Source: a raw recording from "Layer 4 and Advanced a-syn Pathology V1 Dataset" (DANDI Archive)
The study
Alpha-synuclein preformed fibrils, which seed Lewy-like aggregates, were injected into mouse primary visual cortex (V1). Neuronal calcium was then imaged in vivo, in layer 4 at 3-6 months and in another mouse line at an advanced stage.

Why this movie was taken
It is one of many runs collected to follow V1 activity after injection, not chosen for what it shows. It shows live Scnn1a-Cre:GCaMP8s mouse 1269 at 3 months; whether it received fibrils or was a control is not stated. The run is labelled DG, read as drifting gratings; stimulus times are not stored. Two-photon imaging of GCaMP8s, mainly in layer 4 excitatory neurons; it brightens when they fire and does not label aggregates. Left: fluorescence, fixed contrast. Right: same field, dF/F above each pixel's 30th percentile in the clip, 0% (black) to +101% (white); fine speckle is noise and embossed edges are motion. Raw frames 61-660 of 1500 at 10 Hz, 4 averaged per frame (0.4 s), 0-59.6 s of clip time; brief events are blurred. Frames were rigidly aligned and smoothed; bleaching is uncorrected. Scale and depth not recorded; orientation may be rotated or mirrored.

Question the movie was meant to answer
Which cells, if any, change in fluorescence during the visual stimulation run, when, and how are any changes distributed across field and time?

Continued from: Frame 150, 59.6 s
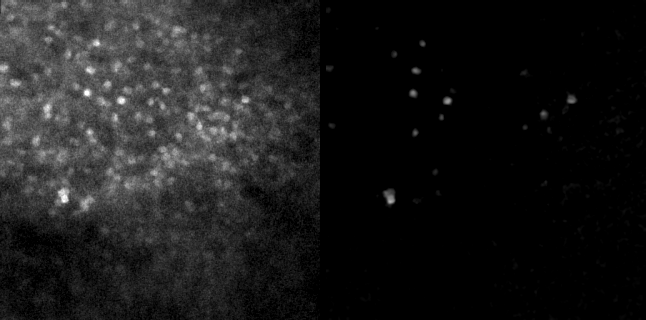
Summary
Layer 4 excitatory neurons receive thalamic visual input. When they fire, calcium enters and GCaMP8s brightens; clearance then dims it. This minute shows sparse activity passing between cells, not a population switching on and off together. Measured against each soma's own surroundings, about a dozen cells are strongly active at 0.0 s, two to four around 12–13 s, about fourteen at 35–37 s, two to five at 46–52 s and about ten at the end. Some bursts last a second or two; one lower-dense neuron builds from 18.4 s, stays near the top of the scale until 28.0 s and winds down by 29.6 s. Beneath this staggered turnover is a slower exchange: an upper-dense group builds from about 27–33 s, is most active together at 33–36 s, breaks up cell by cell through the mid-40s, and returns from 55 s. Diffuse signal declines over the minute and dips by 10–17% around 15.6, 32.0, 43.6 and 57 s. The dips spare the soma pattern, so weaker excitation or light collection, or broad neuropil quieting, is likelier than focus. They make later responses look weaker than they are. A real small plane change is likelier around 25–28 s.

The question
Partly answered. A scattered minority change, about a quarter of the somata followed, mostly within the dense label, with a few toward its sparse side, at the field's edge and in the poorly labelled margin (24.4 s). Onsets are mostly staggered: 2.0–2.4 s, 7.6 s, 18.4–20.4 s, 23.6 s, 32.0–33.6 s, 51.2–53.6 s and 55.2–59.6 s. Changes that persist against falling haze, as at 29.6 and 57 s, are most secure. The movie cannot say which responses are grating-driven: stimulus times are missing, and a spontaneous run from the same mouse a month later shows similar numbers of active cells and similar field-wide dips. Nor can it say whether fibrils altered them, because this animal's treatment is unknown.

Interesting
1. A group recurs. Eight of the nine most active somata at 57–59.6 s were also among the eleven most active at 33–36 s, and none of these was strongly active at 49–53 s. This could reflect a repeated grating, a spontaneous ensemble, or partly a slow focus change, since quiet somata shift slightly in the same way. Confidence is high for recurrence, low for its cause. Test: correlate the full recording with stimulus times, compare with grey-screen runs, and track depth with a calcium-independent reference.

2. Activity durations differ widely, even between touching cells: at 48–50 s one deep soma hands over to its neighbour. This could reflect thalamic drive, inhibition, running or arousal, or calcium handling. Confidence is high for the difference, low for its cause. Published jGCaMP8s half-decay in a mouse V1 visual response is about 0.2 s (PMC10060165), so many-second signals probably need continued firing. Test: record locomotion and pupil, and calibrate decay against spikes by cell-attached recording.

3. Some somata are bright in raw fluorescence but barely change, such as one near the lower dense label at 40.0 s. They may have high expression, frequent firing or raised resting calcium. Confidence is moderate for the mismatch, low for its cause. Test: image a calcium-independent reference or lifetime indicator, follow the cells across sessions, and stain afterwards for phosphorylated alpha-synuclein.

